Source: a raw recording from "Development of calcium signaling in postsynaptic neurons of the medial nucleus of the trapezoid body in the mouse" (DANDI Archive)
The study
The authors image calcium in neurons of the medial nucleus of the trapezoid body (MNTB), an auditory brainstem relay, in slices from mice aged one day to three weeks, while giving transmitter receptor agonists or trains of electrical stimuli. Hearing starts at about day 12.

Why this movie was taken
It is one of many recordings made to compare transmitter responses across ages, not chosen for what it shows. The slice is from a postnatal day 1 mouse (sex unknown). GABA and glycine are applied according to the caption; the session name mentions only GABA. Application times and doses are not stored. Widefield GCaMP fluorescence brightens as calcium rises. Left: fluorescence at fixed contrast, not corrected for bleaching. Right: smoothed change from each pixel's first 40 s, roughly corrected for bleaching (black -1.8%, dark grey none, white +5.4%). Background was not subtracted and motion not corrected; paired light and dark edges can mean movement, slowly darkening cells bleaching, and bands or uniform shifts optics. 199 frames, about 3 s apart, 0 to 595.1 s; pixels binned 2x2; scale not recorded. No structures are labelled.

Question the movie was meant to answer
Does calcium in the day 1 MNTB slice change when GABA and glycine are applied and, if so, when, where and in which direction?

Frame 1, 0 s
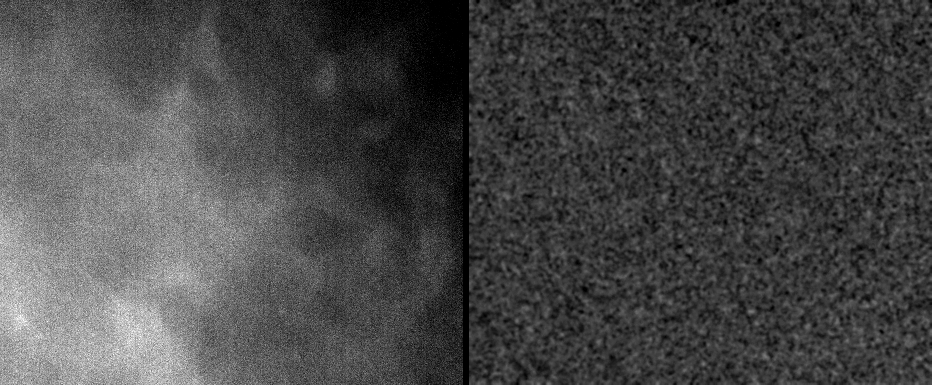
MNTB principal neurons are glycinergic relay cells that, in the mature circuit, turn excitation from the cochlear nucleus into precisely timed inhibition of other auditory nuclei. At postnatal day 1 this mouse is well short of hearing, and the large calyx of Held terminals that will drive these neurons are known from other work to be only starting to form. GABA and glycine open chloride channels, so their effect depends on the chloride gradient. Immature auditory brainstem neurons generally hold high internal chloride, because uptake outweighs extrusion by KCC2; chloride then leaves, the membrane depolarizes, and voltage-gated channels may admit calcium. If the gradient were already mature, or the open channels merely shunted the membrane, GCaMP should stay flat or dip.

The slice now appears to be at rest. GCaMP fluorescence is diffuse, probably mixing out-of-focus cells and neuropil with tissue autofluorescence, and only a few soft, rounded profiles toward the dim edge could be somata. No cell or group rises above the grain in the change map, including the enlarged region. This frame belongs to the 40 s reference period, so it shows no distinct calcium event, but says nothing about absolute resting calcium.

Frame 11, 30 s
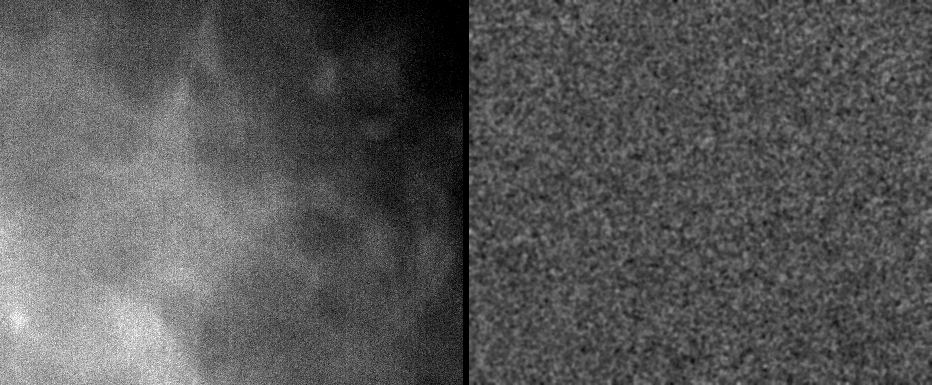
The MNTB slice still behaves like resting tissue: no neuron or cluster has separated from its surroundings in the change map, and the soft, soma-like profiles near the dim edge keep their places without flashing. The map does lighten slowly, by about 0.7% and almost evenly, over bright tissue and the dim margin alike. The uncorrected fluorescence rises by the same amount, so the bleaching correction is not the cause. A calcium rise through voltage-gated channels should be strongest in responding somata and their neuropil, so this spread without cell outlines more likely reflects a slight change in illumination or focus. A weak rise shared by many out-of-focus cells cannot be excluded.

Spontaneous activity occurs in immature auditory circuits in other work, but none is resolved here, which may reflect quiet cells or blur and slow sampling. Because these frames still lie within the reference period, the drift gives no evidence that GABA or glycine has begun to act. A real response would need to exceed this drift or pick out individual cells.

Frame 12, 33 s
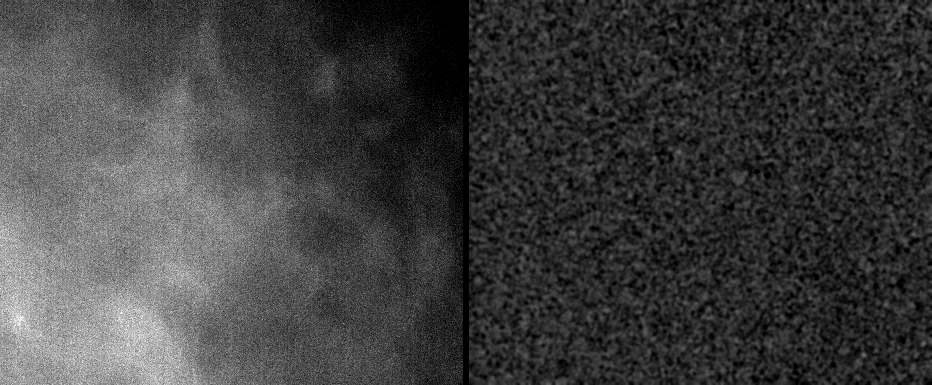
The MNTB slice shows no cell-specific calcium change. Between consecutive frames about 3 s apart, GCaMP signal drops by about 1.1%, almost evenly across the bright tissue and the dim margin, from slightly above the reference to slightly below it. Calcium extrusion, or a chloride-driven hyperpolarization closing calcium channels, should differ between somata, neuropil and poorly labelled tissue. A step this uniform, which scales with how bright each part of the tissue already is, is more likely a small change in lamp output or detection.

One faint, rounded patch stands slightly above its neighbours in the darker map. It could be a single soma with a tiny calcium rise, but it barely exceeds the grain and appears in only this frame, so I would not call it activity. The reference period is still running, and nothing here indicates that GABA or glycine has reached the neurons. Field-wide steps of about this size are therefore not evidence of a response on their own.

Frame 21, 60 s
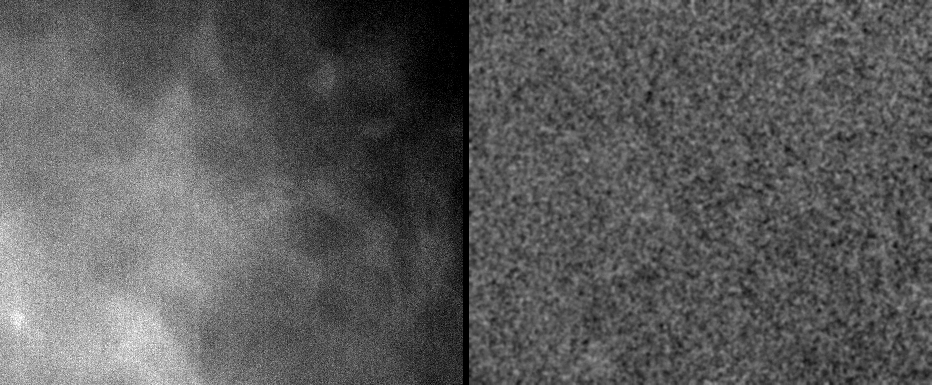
The MNTB neurons still show no calcium response that can be assigned to a cell. GCaMP signal recovers from the dip at 33 s and ends slightly above reference, but bright tissue and the poorly labelled margin lighten together, with no soma or patch leading. If GABA or glycine were depolarizing these cells enough to open calcium channels, somata and labelled neuropil should rise first and most. A lamp or detection shift remains the likelier cause, especially since dark bands along two edges at 51 s, gone by 54 s, show that illumination or readout was unstable.

The faint rounded patch at 33 s does not persist, which fits noise better than an active soma. By 60 s the map is slightly mottled, probably from small movement or uneven bleaching. The reference period has ended, so a weak response shared by blurred cells could be starting, but it would have to keep growing or resolve into cells to be convincing.

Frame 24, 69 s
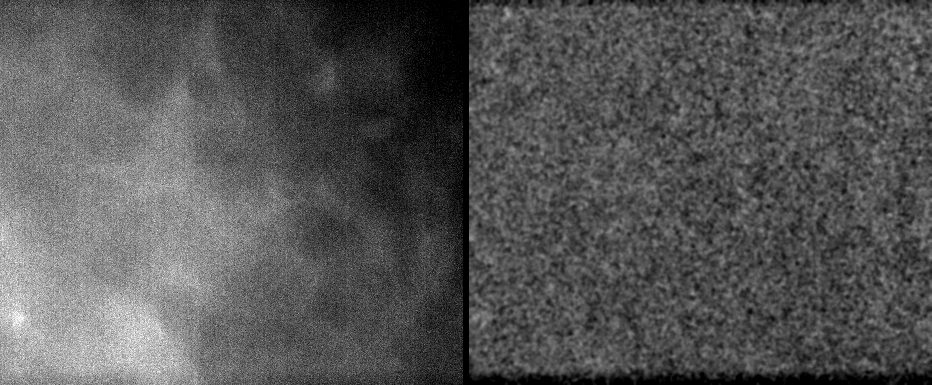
The MNTB neurons remain without a detectable calcium response: no soma or neuropil patch rises above its surroundings in the GCaMP change map. The possible weak shared rise raised at 60 s does not keep growing. The signal falls over bright tissue and poorly labelled margin alike at 66 s, then returns by 69 s to about its 60 s level, which argues against a building agonist-driven depolarization.

At 63 s deep, straight-edged dark bands cut across every structure along two opposite edges and are gone one frame later. Calcium extrusion or chloride-driven inhibition would follow cells, not such borders, so light and camera readout probably fell briefly out of step. The soma-like profiles are unchanged afterward, so the tissue itself was not disturbed. Either GABA and glycine have not yet reached these cells, or any effect is too small to see; these frames cannot tell which.

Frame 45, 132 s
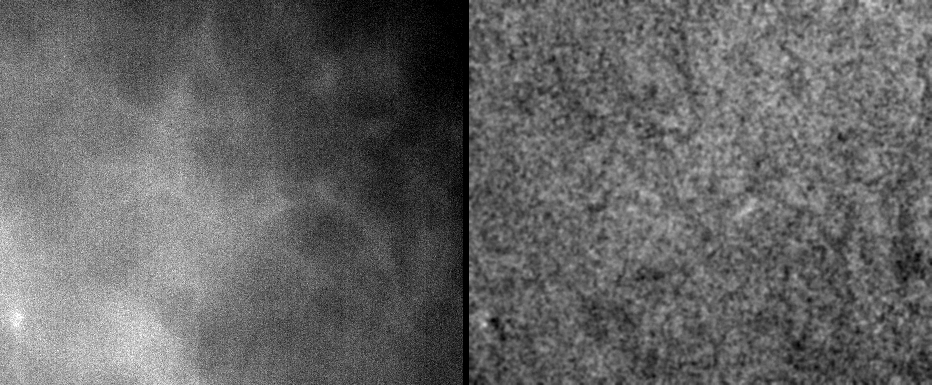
The MNTB neurons still give no clear calcium response to GABA or glycine; what changes is partly the slice's position or focus. From about 90 s a short oblique streak emerges beside a soft fold in the tissue, with a dark patch next to it by 111 s, and it persists to 132 s. The compact bright body, perhaps a strongly labelled soma or debris, acquires a similar light and dark pair and sits very slightly displaced. A calcium rise would fill a soma or process without a matching loss alongside it, so these pairs fit slow tissue drift.

GCaMP signal also climbs gradually across the whole slice over this minute, by about 0.7%, and somewhat more in the central labelled tissue than in the brightest tissue. The uncorrected fluorescence rises too, so bleaching correction does not produce it. A weak, shared calcium rise in blurred neuropil is possible, but no somata stand out within it and one soft, soma-like profile near the dim margin becomes slightly fainter. Slow defocus or a drift in illumination is likelier, and the climb continues a trend present since the reference period.

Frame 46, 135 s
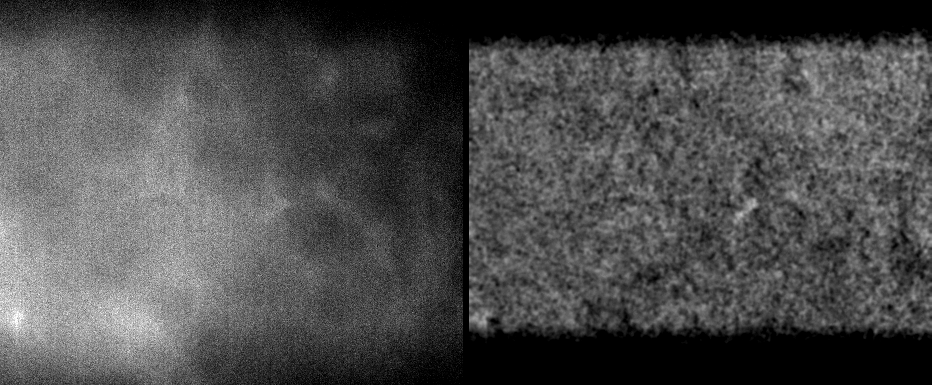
The MNTB neurons show no calcium rise in this single 3 s step; instead the whole slice loses about 0.5% of its GCaMP signal. The fall is visible in the part of the field clear of the straight dark bands that again cut across all tissue at two opposite edges, as at 63 s. The bands are optical. The wider fall may be optical too, because it comes in the same frame, although calcium falling in many blurred cells could add to it.

One soft, soma-like profile near the dim margin looks slightly darker than before. In one noisy frame this could be a lower calcium level, a small change in focus, or chance. The oblique streak beside the fold and a second faint streak near the rounded dim area remain, with dark patches beside them, which still fits slow displacement. The tissue itself makes no measurable jump between these frames, so there is no sign of a sudden push from the bath. Neither change by itself dates the GABA or glycine application.

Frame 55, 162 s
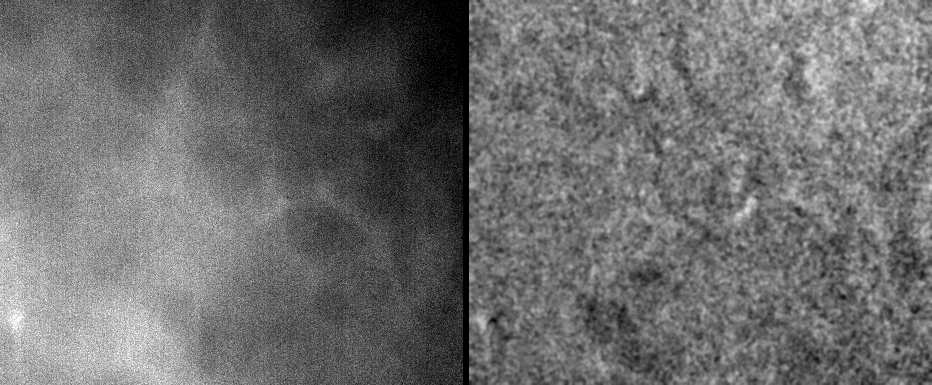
The MNTB slice now goes through its largest slow change so far. GCaMP signal bottoms at 138 s, about 0.4% above reference, then climbs over some 20 s to about 1.5% at 162 s. The uncorrected fluorescence climbs equally, so this is not a product of bleaching correction. GABA or glycine depolarizing many out-of-focus neurons could raise calcium this gradually. Against that, no soma leads and the poorly labelled margin rises as much as labelled tissue, so a change in focus, bath level or illumination remains possible.

One soma-like profile near the dim margin does change on its own. Between 132 and 141 s it loses about a quarter of its contrast against its surroundings, without a matching gain beside it, and then holds level. This is the fastest local change yet. Chloride-driven hyperpolarization or shunting could lower resting calcium in a cell, but a small drop out of focus would look the same.

Two soft patches near the brightly labelled tissue stay darker than their surroundings and may be out-of-focus cells bleaching or defocusing. The oblique streak keeps its dark neighbour, consistent with continued slight displacement. The timing makes agonist arrival plausible here, but not established.

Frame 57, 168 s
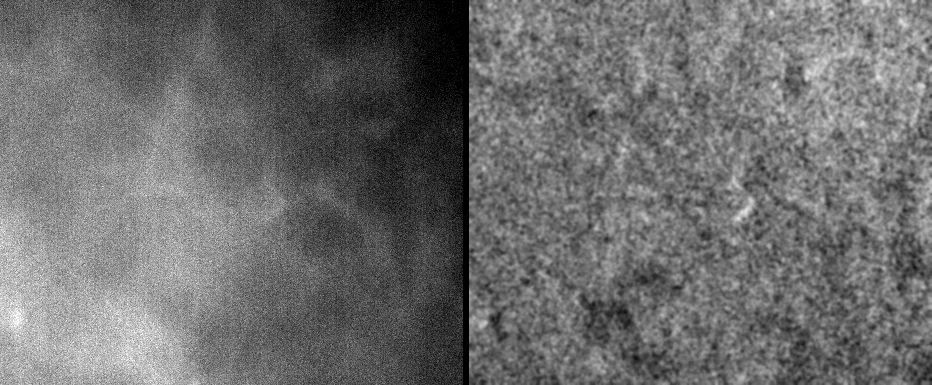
The MNTB neurons still show no calcium response that can be assigned to a cell. The slow brightening described at 162 s does not keep building: GCaMP signal falls across the whole slice at 165 s and is back near its earlier level at 168 s. Cells sharing a chloride-driven calcium rise would not be expected to lose and regain it together, in labelled tissue and poorly labelled margin alike, so lamp or detection flicker remains likelier. A weaker rise could still hide beneath flicker this large.

The two soft patches near the brightly labelled tissue dip and recover with everything else but stay darker than their neighbours, which fits local bleaching or defocus better than newly started inhibition. The oblique streak persists, and by 168 s a short second limb meets it at an angle, beside a faint dark line. This bent outline follows the fold, so slight tissue displacement explains it better than calcium entering a process.

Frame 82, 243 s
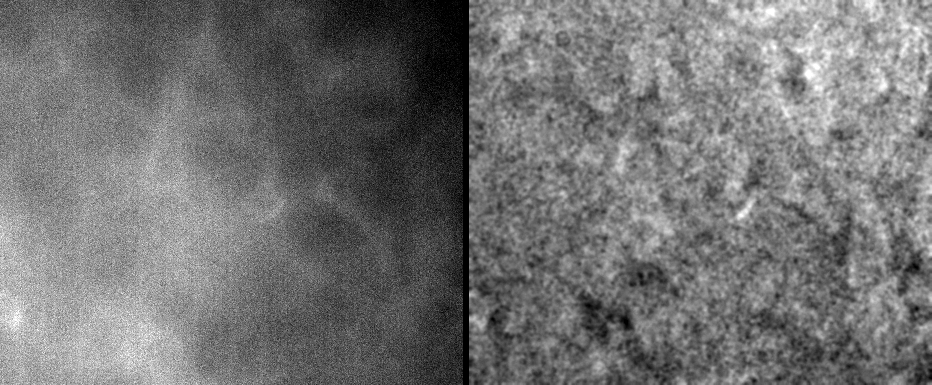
The MNTB slice enters a sustained bright state: GCaMP signal steps up by about 0.6% at 174 s and then stays near 2% above reference, with little further change, to 243 s. The step is so quick and broad that part of it may be optical. The plateau is different from the brief lamp-like dips, because the uncorrected fluorescence holds it for over a minute and the brightest labelled tissue gains only about half as much as the rest. Neurons held depolarized by GABA or glycine could keep calcium raised like this in blurred somata and neuropil. However, unlabelled-looking dark ovals rise too and no soma stands out, so slow focus or illumination change is not excluded.

A compact bright spot beside the darkening soma-like profile near the dim margin is distinct by 180 s and still there at 243 s. It abuts a dark patch, which fits a displaced or refocused profile better than one active neuron. A second, rounder profile nearby also begins to lose signal from about 219 s. Within the labelled tissue, a small profile slowly gains contrast, reaching about 5% above its surroundings, too gradually for a calcium transient. The fold keeps its streak and dark line, as the slice continues to creep.

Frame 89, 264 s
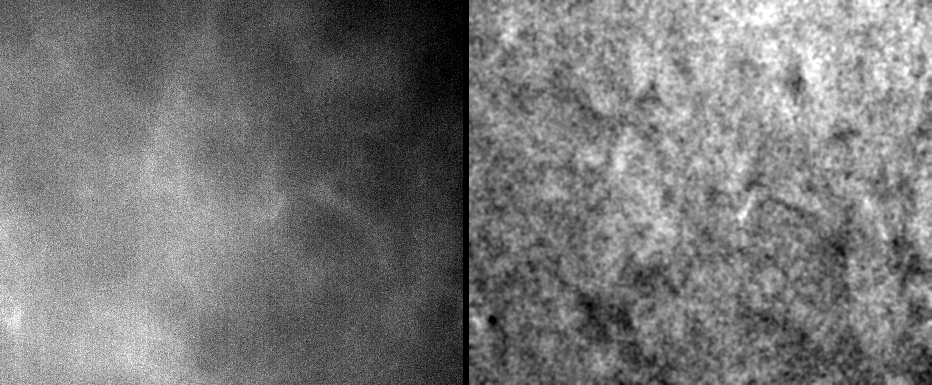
The MNTB slice stays in its raised state, and GCaMP signal reaches its highest level at 261 s, about 2.2% above reference. The central labelled tissue leads this last rise, gaining roughly 1% on the rest of the field, while the brightest tissue lags but remains above reference. A shared calcium rise in out-of-focus neurons and neuropil is a real candidate, since this patch does not follow brightness as lamp flicker does. Still, no somata emerge within it, so thicker or better focused tissue moving into view could look alike.

Slow displacement continues. By 264 s the compact, strongly labelled body has a sharp dark spot beside a light edge, and a pale streak lies along the far limb of the curved fold while the dark line on its near limb persists. Paired gains and losses on the sharpest structures are what a small shift produces, whereas calcium entry would fill somata.

The candidate cell near the dim margin weakens as evidence: its bright spot blends into generally raised surroundings by 264 s, while its dark partner remains.

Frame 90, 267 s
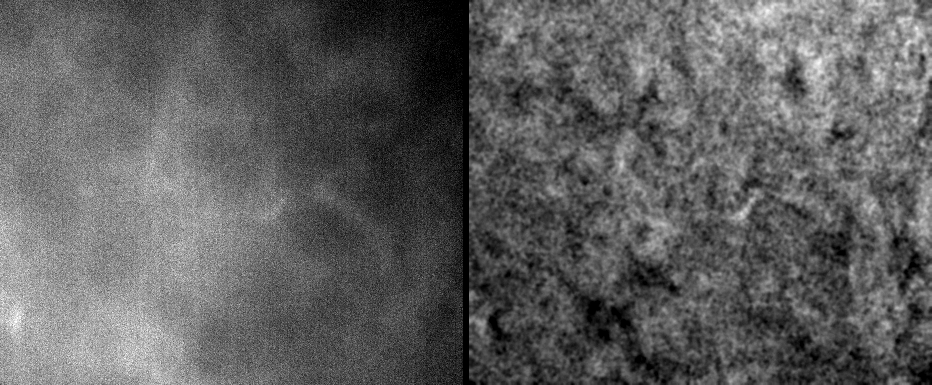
The MNTB neurons show no cell-specific calcium change in this single 3 s step. GCaMP signal falls by about 1.2%, across bright tissue and poorly labelled margin together, and in proportion to how bright each part already was, like the earlier lamp-like drops. Calcium extrusion or chloride-driven inhibition should differ between somata, neuropil and weakly labelled tissue, so most of this fall is probably optical. A smaller true decline from the raised state could be hidden inside it.

The slice makes no measurable jump. The dark spot beside the compact, strongly labelled body looks broader, and the streaks along the fold look softer, but changes this small in one dimmer, noisier frame do not show movement. The slow creep seen earlier is enough to explain the light and dark pairs.

The dark patches stand out more as their surroundings fall, but were already present, so they do not mark new inhibition. Nothing in this step dates GABA or glycine arrival or removal.

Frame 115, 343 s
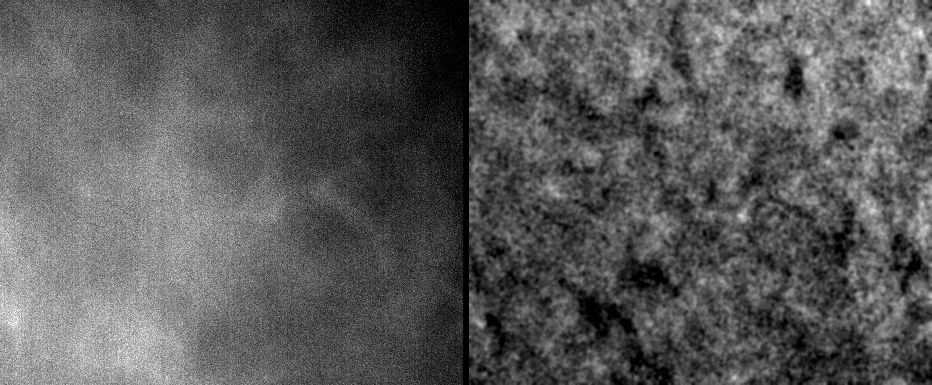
The MNTB slice leaves its raised state: GCaMP signal is back near 1.6% above reference at 270 s, then declines to about 0.5% by 343 s, the level it had before the climb. Brief lamp-like dips at 301, 316 and 328 s sit on this fall. The first part of the decline is steepest in the central labelled tissue that had led the last rise, so it is not simply lamp flicker. Recovery of calcium as GABA or glycine washes out would look like this, and so would tissue leaving focus, which the softening fold suggests.

The soma-sized profiles near the dim margin keep losing signal relative to their surroundings. The clearest has a patchy light edge until 319 s; that edge then weakens while its dark core becomes more compact. The second, rounder profile continues the slow loss begun before this interval and is plain from 319 s. Labelled somata slipping out of focus, or bleaching faster than average, fit this gradual course. Chloride-driven lowering of resting calcium is possible, but no sharp, shared onset supports it.

Meanwhile the small profile within the labelled tissue grows to about 8% above its surroundings, and the oblique streak shrinks toward a small spot, both consistent with continued drift through the focal plane.

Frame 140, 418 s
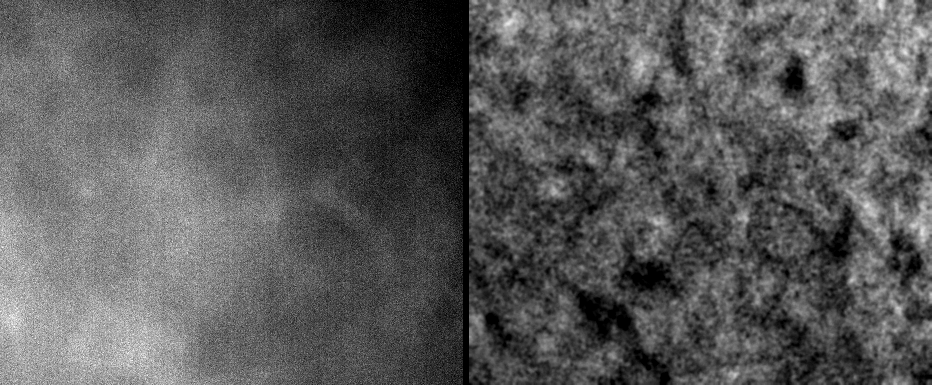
The MNTB neurons still show no calcium rise that can be assigned to a cell, and the slice holds near its pre-climb level, about 0.3% above reference. The soma-sized profiles near the dim margin remain below reference. The larger one keeps a solid dark core in the same place, with persistently paler tissue along one side; the rounder one stays about the same from 394 s. The paler flank suggests some displacement or refocusing besides bleaching. Lower resting calcium from chloride-driven hyperpolarization or shunting is possible, but the profiles do not recover although the whole-slice brightening has gone, so a shared drug washout does not reverse them.

The whole slice dims at 355 and 391 s and brightens by about 0.6% at 412 s, partly settling by 418 s; straight-edged bands cut across it at 373, 379, 391 and 397 s. These quick steps scale with brightness and are best read as optical.

The small profile within the labelled tissue edges up to about 9% above its surroundings while the original compact body fades. Opposite slow trends in two bright structures fit tissue moving in depth better than one cell gaining calcium. GABA or glycine arrival still cannot be dated from this interval.

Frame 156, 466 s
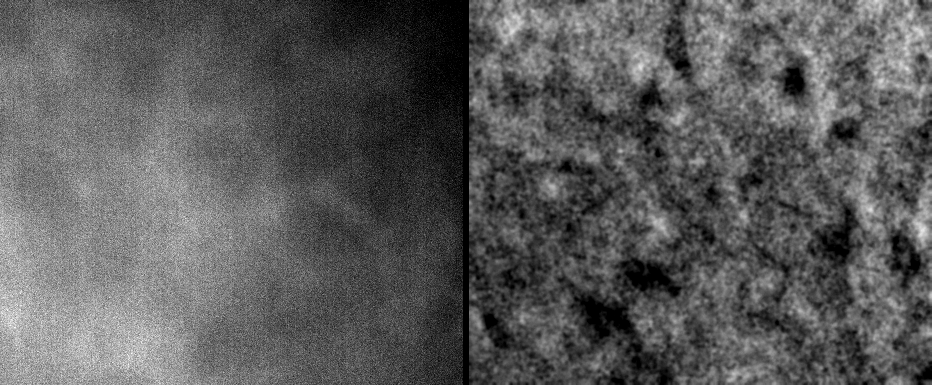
The MNTB neurons still show no calcium rise, and the soma-sized profiles near the dim margin neither recover nor lose more signal in any lasting way. Both keep their places, and their small changes in outline are no larger than the flicker between frames. A dark state held this long, without a step, fits accumulated bleaching or defocus better than a drug effect that starts and washes out. A standing fall in resting calcium from chloride-driven hyperpolarization or shunting cannot be excluded.

The slow drift through focus continues without a jump. The original compact, strongly labelled body fades further, while the small profile within the labelled tissue levels off at about 10% above its surroundings. A soft triangular profile near the dim margin, shaped like a soma with processes, is also becoming easier to see. One structure fading as others sharpen is what a sinking or rising slice produces. A faint pale strip lies between the two dark profiles; it could be neuropil gaining calcium, but it fills no soma. The straight dark bands at 433 s are optical. GABA or glycine arrival remains undated.

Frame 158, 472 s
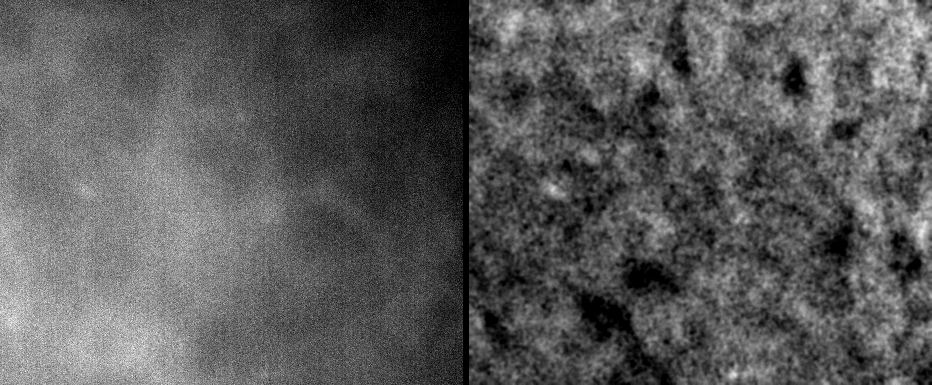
The MNTB neurons still show no calcium response that can be assigned to GABA or glycine. GCaMP signal falls by about 0.8% across bright tissue and poorly labelled margin together at 469 s, then returns by 472 s close to its 466 s level. The fall scales with how bright each part already is, so it again fits lamp or detection flicker better than inhibition that comes and goes in every structure at once.

The small profile within the labelled tissue looks more compact at 472 s, but its brightness relative to its surroundings is unchanged within the frame-to-frame noise. It therefore shows no calcium transient. If it is a soma, its high level was reached gradually before this interval, which fits a cell coming into focus at least as well as sustained calcium loading.

The soma-sized dark profiles near the dim margin persist, their small changes within flicker, with no clear sign of recovery or washout.

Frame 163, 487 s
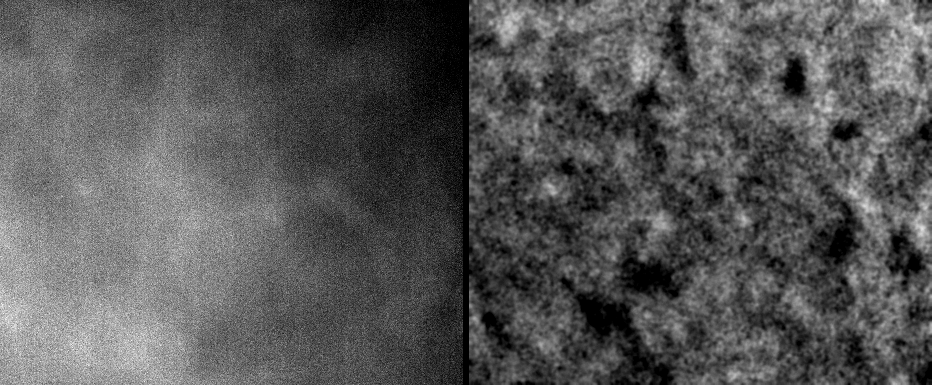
The MNTB neurons still show no calcium response that can be assigned to GABA or glycine, and the slice is essentially unchanged over these 15 s. The small profile within the labelled tissue stays about 10% above its surroundings, varying by a percent or so from frame to frame without building. A soma answering a fresh depolarization should step up and hold or decay, so noise is enough to explain its flicker.

A dark patch lies inside the fold's far limb, directly against the pale streak, and by 487 s its edge runs a little more clearly along that streak. Loss and gain side by side along a tissue border fit slight displacement or refocusing better than one cell losing calcium while neighbouring neuropil gains it.

The soma-sized dark profiles near the dim margin keep their places and depth. Bleaching or defocus remains likelier than chloride-driven inhibition, since nothing starts, recovers or washes out here.

